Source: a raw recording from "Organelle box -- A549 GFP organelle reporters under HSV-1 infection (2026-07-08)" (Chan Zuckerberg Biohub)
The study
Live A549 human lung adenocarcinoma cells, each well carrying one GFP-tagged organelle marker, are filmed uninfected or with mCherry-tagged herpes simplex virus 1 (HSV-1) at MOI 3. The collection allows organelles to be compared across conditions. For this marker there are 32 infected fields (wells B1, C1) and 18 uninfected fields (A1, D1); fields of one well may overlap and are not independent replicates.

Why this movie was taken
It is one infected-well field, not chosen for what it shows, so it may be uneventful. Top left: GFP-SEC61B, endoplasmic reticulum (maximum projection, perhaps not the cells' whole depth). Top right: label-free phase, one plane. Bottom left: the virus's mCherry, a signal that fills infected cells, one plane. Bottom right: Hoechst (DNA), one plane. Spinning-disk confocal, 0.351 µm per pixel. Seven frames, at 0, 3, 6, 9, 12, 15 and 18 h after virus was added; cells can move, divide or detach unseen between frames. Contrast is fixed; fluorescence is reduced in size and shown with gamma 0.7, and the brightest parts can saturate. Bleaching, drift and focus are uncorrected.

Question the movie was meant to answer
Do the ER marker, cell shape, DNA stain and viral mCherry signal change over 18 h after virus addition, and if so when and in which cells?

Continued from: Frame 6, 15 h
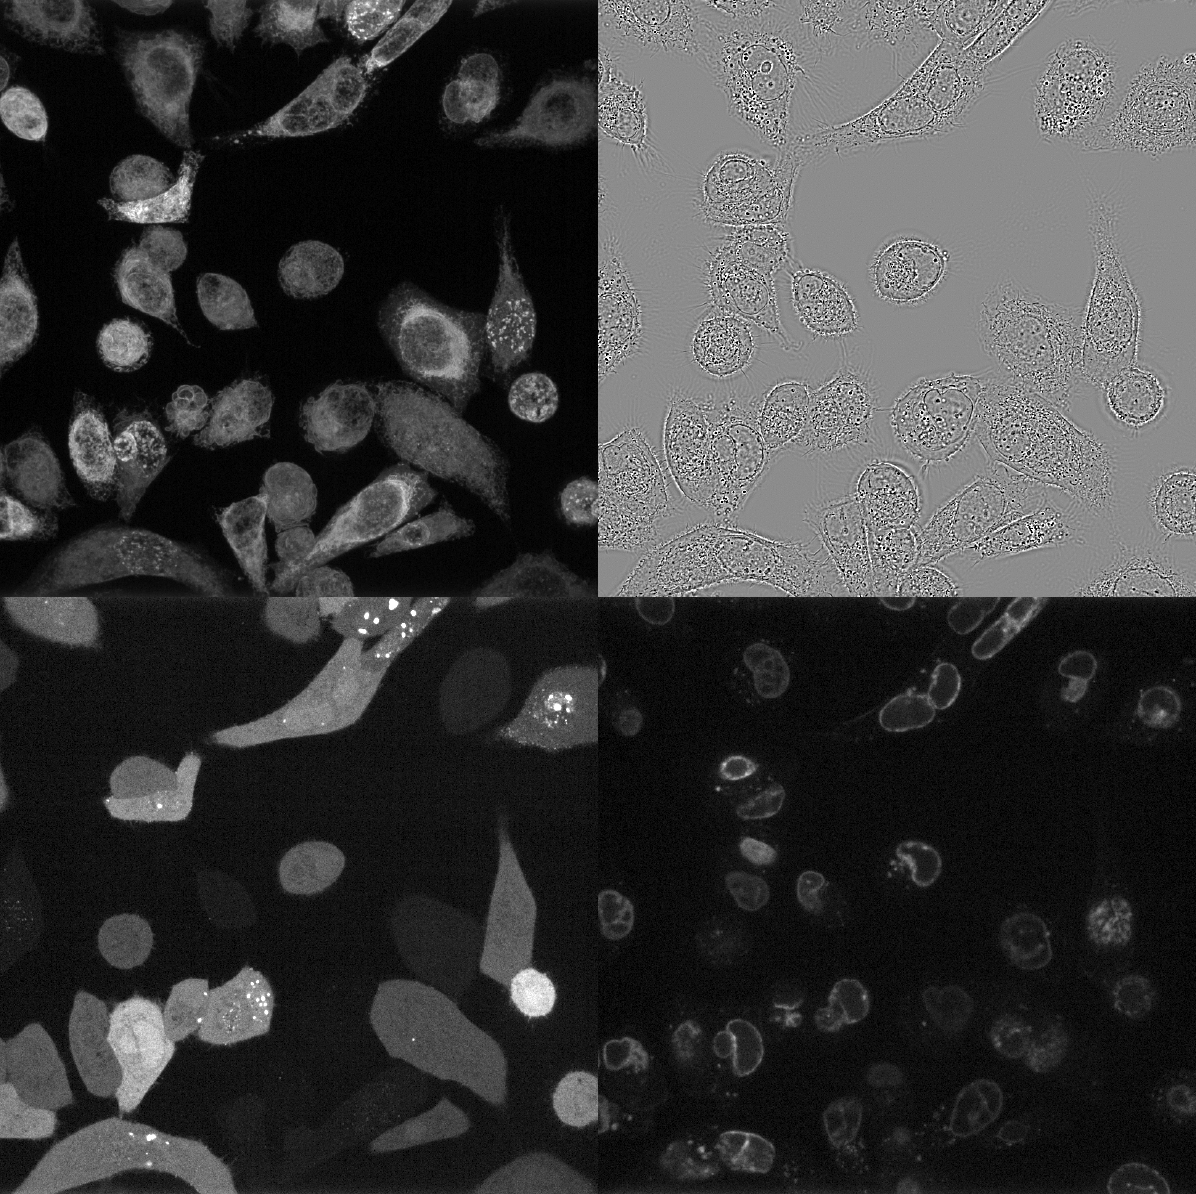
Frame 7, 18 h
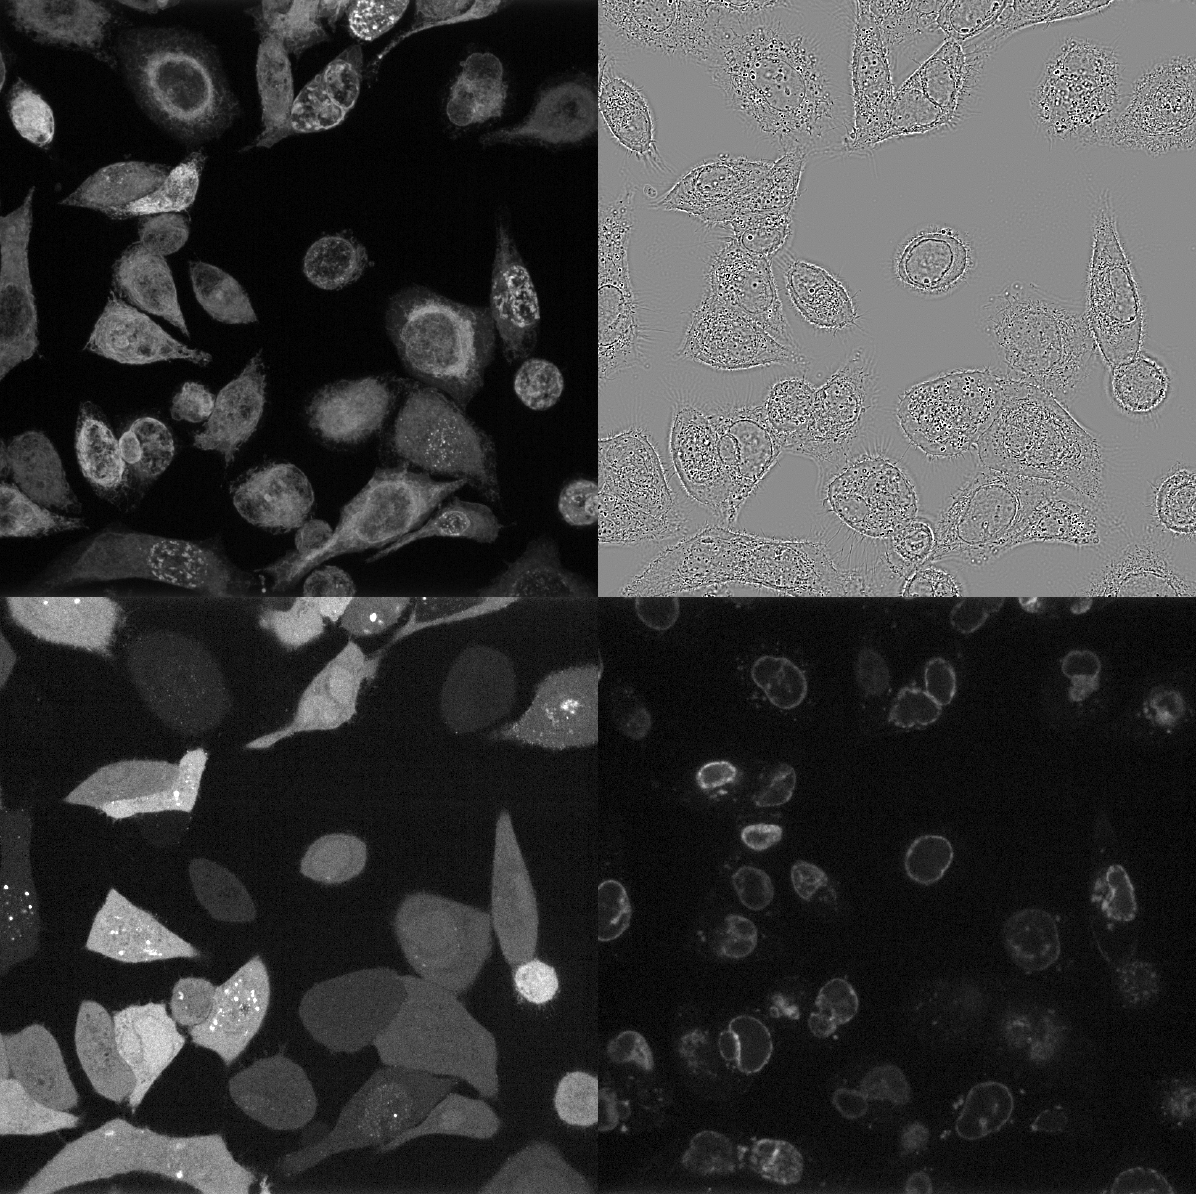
Viral expression now reaches most cells. Several that were negative or barely positive at 15 h, including the cell with the perinuclear ER ring and the one beside the large polygonal positive, carry clear mCherry; a few cells still show almost none, among them a strongly SEC61B-bright cell at the left.

ER remodelling appears to lag expression. The polygonal and long upper positives, which lacked strong SEC61B puncta at 15 h, now have them over or around their nuclei. In the spindle and the lower-edge cell, puncta have become coarser patches and streaks, consistent with growing envelope folds or clustered ER. The newly bright perinuclear-ring cell stays reticular. Uninfected cells of the same age keep a lacy ER without such nuclear puncta, and other infected fields develop them, so the change is tied to infection.

The isolated oval cell's crescent of DNA is now a thin, complete rim. The broad upper-left cell now has a sharp rim and its first faint mCherry, so its chromatin began moving before its reporter appeared.

Rounding remains reversible: a sphere has respread into a strongly positive triangle with mCherry puncta. No positive cell is seen lysing. Uninfected fields have become nearly confluent and contain dividing cells, whereas this field stays open and shows no mitotic figures.

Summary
These A549 cells change from protein-secreting epithelial cells into virus producers on individual schedules. At 0 h SEC61B marks a lacy ER continuous with the nuclear envelope, most nuclei are textured, and no cell shows mCherry. From 3 to 6 h cells contract, round and separate; at 6 h the reporter is just detectable in at least two cells, with possible traces in a few more. By 9 h about ten cells express mCherry clearly, and several nuclei have a thin DNA rim around a dim interior, as expected if viral replication compartments displace host chromatin. Expression spreads through 12 and 15 h and reaches most cells by 18 h. SEC61B becomes speckled in two positives at 12 h. Puncta appear over more positive nuclei at 15 h and coarsen in some by 18 h, probably through envelope folding or ER clustering during virus assembly and egress. Rounding is reversible in several cells, and no positive cell is seen lysing. Three uninfected fields instead fill in, contain dividing cells, and show no mCherry, very few rim-like nuclei and no coarse nuclear SEC61B puncta. Staggered onset could reflect genome dose, entry time or secondary spread; onset differences of over 3 h are known even without spread (PMC5671993).

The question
Largely answered: all four readouts change. Cell shape changes first (3 to 6 h), before reliable mCherry: cells cover about 78% of the field in phase at 0 h, 70% at 6 h and 63% from 12 h, while all three uninfected fields examined rise to 94% or more by 18 h. mCherry is first detectable at 6 h, clear at 9 h in a subset, and in most cells by 18 h. DNA rims appear at 9 h, mainly in positives, and are widespread at 15 to 18 h. ER speckling begins at 12 h in the right-hand spindle and its round neighbour; the polygonal and long upper positives follow by 18 h. Some positives keep a reticular ER. Two other infected fields, one from this well and one from C1, show the same sequence of contraction, reporter and DNA rims, and ER puncta by 18 h, so these changes go with infection, although few wells are compared. Nuclear Hoechst roughly halves by 6 h here against a fall of about 10 to 40% in uninfected fields, so bleaching or dye loss may contribute, with lifted nuclei a likely addition. Three-hour gaps limit timing and cell tracking.

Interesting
1. SEC61B forms a dense perinuclear ring in cells with little reporter: one at 15 h, before its mCherry rises clearly, and the broad upper-left cell at 18 h. This might be an early ER stage preceding puncta, but some uninfected cells also have dense perinuclear ER, so ordinary crowding is at least as likely. Confidence is very low. Test by filming every 15 minutes with an immediate-early protein reporter, alongside uninfected cells.

2. ER remodelling does not scale with mCherry. The spindle stays moderately positive while its round neighbour becomes very bright, yet both form puncta. Viral stage may matter more than expression level. Confidence is moderate for the mismatch, low for the cause. Test with late-protein staining, a replication inhibitor and electron microscopy of the same cells.

3. The upper-left cell is developing a DNA rim at 15 h, before its mCherry is detectable at 18 h: its rim-to-centre Hoechst ratio rises from about 1.2 at 12 h to 1.4 and then 2.1. Very few uninfected nuclei exceed 1.3. Chromatin displacement may precede detectable reporter, although single-plane focus could contribute. Confidence is moderate. Test with z-stacks and ICP8 staining of replication compartments.

